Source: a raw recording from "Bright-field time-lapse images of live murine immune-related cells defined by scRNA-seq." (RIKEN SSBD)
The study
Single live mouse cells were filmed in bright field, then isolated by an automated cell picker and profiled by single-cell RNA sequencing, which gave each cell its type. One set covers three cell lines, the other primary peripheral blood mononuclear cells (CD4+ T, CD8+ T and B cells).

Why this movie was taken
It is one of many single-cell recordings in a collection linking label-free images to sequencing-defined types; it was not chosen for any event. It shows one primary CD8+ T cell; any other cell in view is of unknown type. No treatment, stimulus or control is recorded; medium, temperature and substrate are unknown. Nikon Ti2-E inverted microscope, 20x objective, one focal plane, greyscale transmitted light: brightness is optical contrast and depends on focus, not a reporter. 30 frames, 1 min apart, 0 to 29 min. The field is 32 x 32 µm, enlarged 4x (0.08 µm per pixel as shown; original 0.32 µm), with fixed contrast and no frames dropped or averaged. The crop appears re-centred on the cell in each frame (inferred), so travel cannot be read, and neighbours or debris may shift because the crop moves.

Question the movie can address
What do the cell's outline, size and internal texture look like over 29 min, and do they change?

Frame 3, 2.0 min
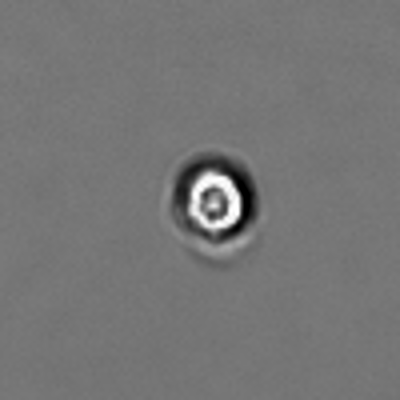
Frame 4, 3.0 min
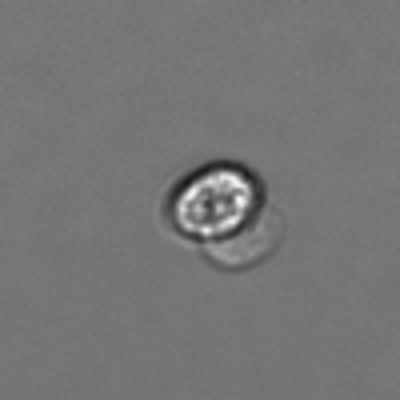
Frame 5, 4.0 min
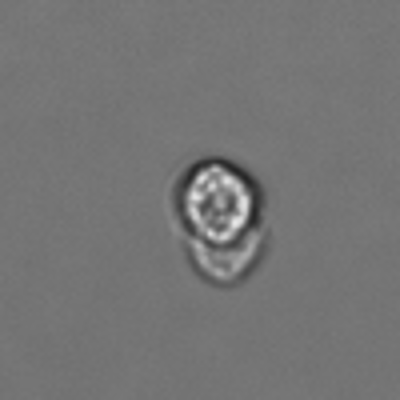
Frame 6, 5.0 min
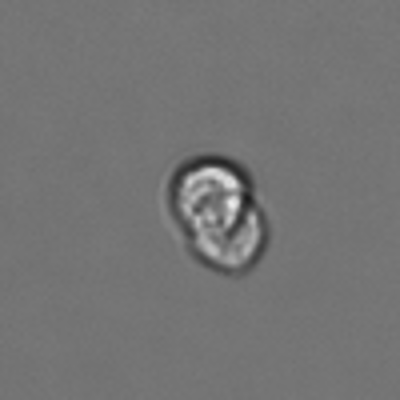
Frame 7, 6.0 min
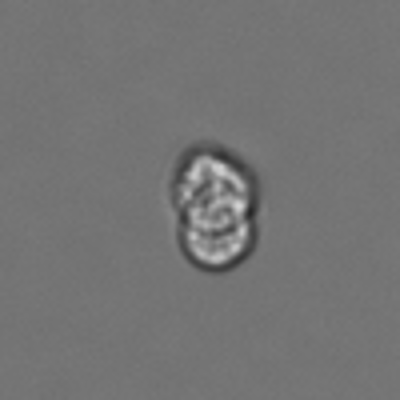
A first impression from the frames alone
Body and lobe exchange optical density: a nucleus passing through a waist, or two objects swapping identity. Seen: at 3 min one dense body has a pale lobe on its leading side. The lobe gains contrast at 4-6 min while the original body loses it. The halves match at 7 min, and at 8 min the leading half is dense and the trailing half pale. The trailing half then fades over 9-10 min. The order is gradual and nearly monotonic, unlike a random tumble. Inference: (a) one cell extended a lamella, moved its nucleus into it and withdrew the emptied rear, a complete crawling cycle of about 8 min without visible confinement; or (b) two bodies at different heights crossed the focal plane in opposite directions. In (b) the body centred after 8 min may not be the one centred at the start, so early images and the later RNA could belong to different cells. The notes considered overlap, but not this switch of tracked identity. The unusually large travel step at 7 min could partly be a change of tracked body, although the notes record both ends advancing.

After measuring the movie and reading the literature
Stitched image overlap shows one cell twice
In this one movie, a T cell that seemed to pass its nucleus into a front lobe was most likely crossing a strip where two microscope images are cross-faded, so the same cell appears twice, about 3 µm apart, one copy fading in as the other fades out.

What could not be tested comes first. The original tiles, their times and any stitching settings are unavailable, so a stitched mosaic is the inferred cause. What follows concerns one event in one movie.

The first reader saw a CD8+ T cell's dense body and pale lobe exchange contrast, and proposed a nucleus passing through a waist or two bodies swapping identity. The exchange is real. The trailing rim fades from 85 to 8 grey levels and the leading rim rises from 16 to 67 between 2 and 11 min, with small reversals at 9 min.

Fixed background texture allowed the cell's travel to be recovered: about 10 µm/min early, nearly stopped from 21 to 28 min. The two bodies stay 2.7-3.7 µm apart in 7 of 7 measured frames and step alike in 6 of 6 intervals. The long step at 7 min belongs to both, so the tracker did not jump.

The decisive evidence lies outside the cell. Background noise dips and recovers while the cell is double. Against absolute position, noise variance follows the curve for a linear cross-fade of two independent images, reaching half its plateau in a strip about 103 µm deep (R2=0.87). The gradient within frames runs top to bottom and reverses after the midpoint. The weight fitted from noise alone agrees with the lower body's share of contrast in 9 of 9 frames (r=0.99, rms 0.06, worst 0.10). Averaging two ordinary frames of this cell, displaced about 3 µm, resembles the real images in 7 of 7 frames, though contrast is somewhat low in all of them. Two full in-focus cells would give too much contrast and area (5 composites).

Averaging of the raw data could therefore have produced this, and probably did. The inference is that the cell moved between exposures of neighbouring tiles, perhaps 20 s apart, and was printed twice in their overlap. The event then gives no reason to suspect that the sequenced cell differs from the imaged one. The delay, and any part played by mis-registration, are untested.

Evidence against deserves weight. Of five other movies opened, none clearly shows a double cell. One (plate8_18) has a noise dip and a fast cell without clear ghosting. Noise was flat in three; plate8_8 was not measured. Some inner arcs hint at two closed outlines, as blended copies also would, and the upper rim broadens a little.

The record does not mention stitching, and its paper was not found. The nearest paper opened, PMC12148041, concerns real elongation and rounding.

Shapes at 2-11 min in this movie should not be read as biology. Background noise may help to screen other crops, but that is untested beyond these.

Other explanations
(a) Nucleus moving through a waist of one cell (about 2%). For: total contrast is that of one cell. Against: it does not explain why empty-background noise halves or why that noise predicts lobe weight. (b) Two cells at different heights or swapping identity (about 2%). For: two rims; some inner arcs exceed the single-cell null (4 min upper, 5 min lower, 6 min upper). Against: multiplying two full single-cell frames gives area 72-80 µm2 and contrast energy 223-315, against 63-70 and 68-117 at 3-9 min (5 composites); the composites used in-focus cells, so a strongly defocused companion is not covered; the noise result is unexplained. (c) End-over-end tumble of a doublet (<1%): projected separation should vary with tilt, and does not. (d) Focus change (<1%). For: the upper rim broadens from 0.76 to 1.0 µm between 4 and 9 min, then 0.84 at 11 min. Against: focus does not halve camera noise with a reversing top-bottom gradient. (e) Change of tracked body as cause of the 7 min step: rejected, both step 13.6-14.3 µm.

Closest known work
Nearest opened: PMC12148041 (passages). Fly fat-body cells swim by actomyosin waves with cycles of elongation and rounding. Same: elongation and rounding of unattached cells. Differs: real shape change with labelled actin and nuclei, not a blended double image. PMC7028084 (passages): primary T cells with reduced Arp3 bleb at the front; same cell type and balloon-like front, but true blebs. PMC2808253 (passages): T-cell line with blebs; no contrast exchange in the passages read. PMC7499394 (swimming lymphocytes) could not be opened. PMC10371227 (abstract only): overlapping cells in bright field, but genuine neighbours. Nothing biological is left as new. That blended mosaics ghost moving objects is general imaging knowledge; I could not search for a paper on it (quota spent).

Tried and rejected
Inner-rim arc test for two closed outlines: mixed, 3 of 10 arcs beyond the 5% single-cell null. Rim-width test for focus: some broadening of the upper rim, none consistent in the lower. I first favoured one elongating cell because total contrast equalled one cell; an average of two copies conserves contrast too, and the background noise decided against it. Rim asymmetry: the trailing rim is deeper at 0-1 min and the leading rim deeper in 17 of 18 frames from 12 min; a different optical position in two tiles could cause this, but it is untested. A pale blob beside the cell at 12 min only is unexplained. Cause of the roughly 10 µm/min travel (stage drift, fluid drift or crawling) is unresolved; four of the five other movies also show mainly down or down-right travel, including a round B cell. Not done: spatial cross-fade fit for plate8_18, noise in plate8_8, and a search for a second, displaced copy of the background texture.

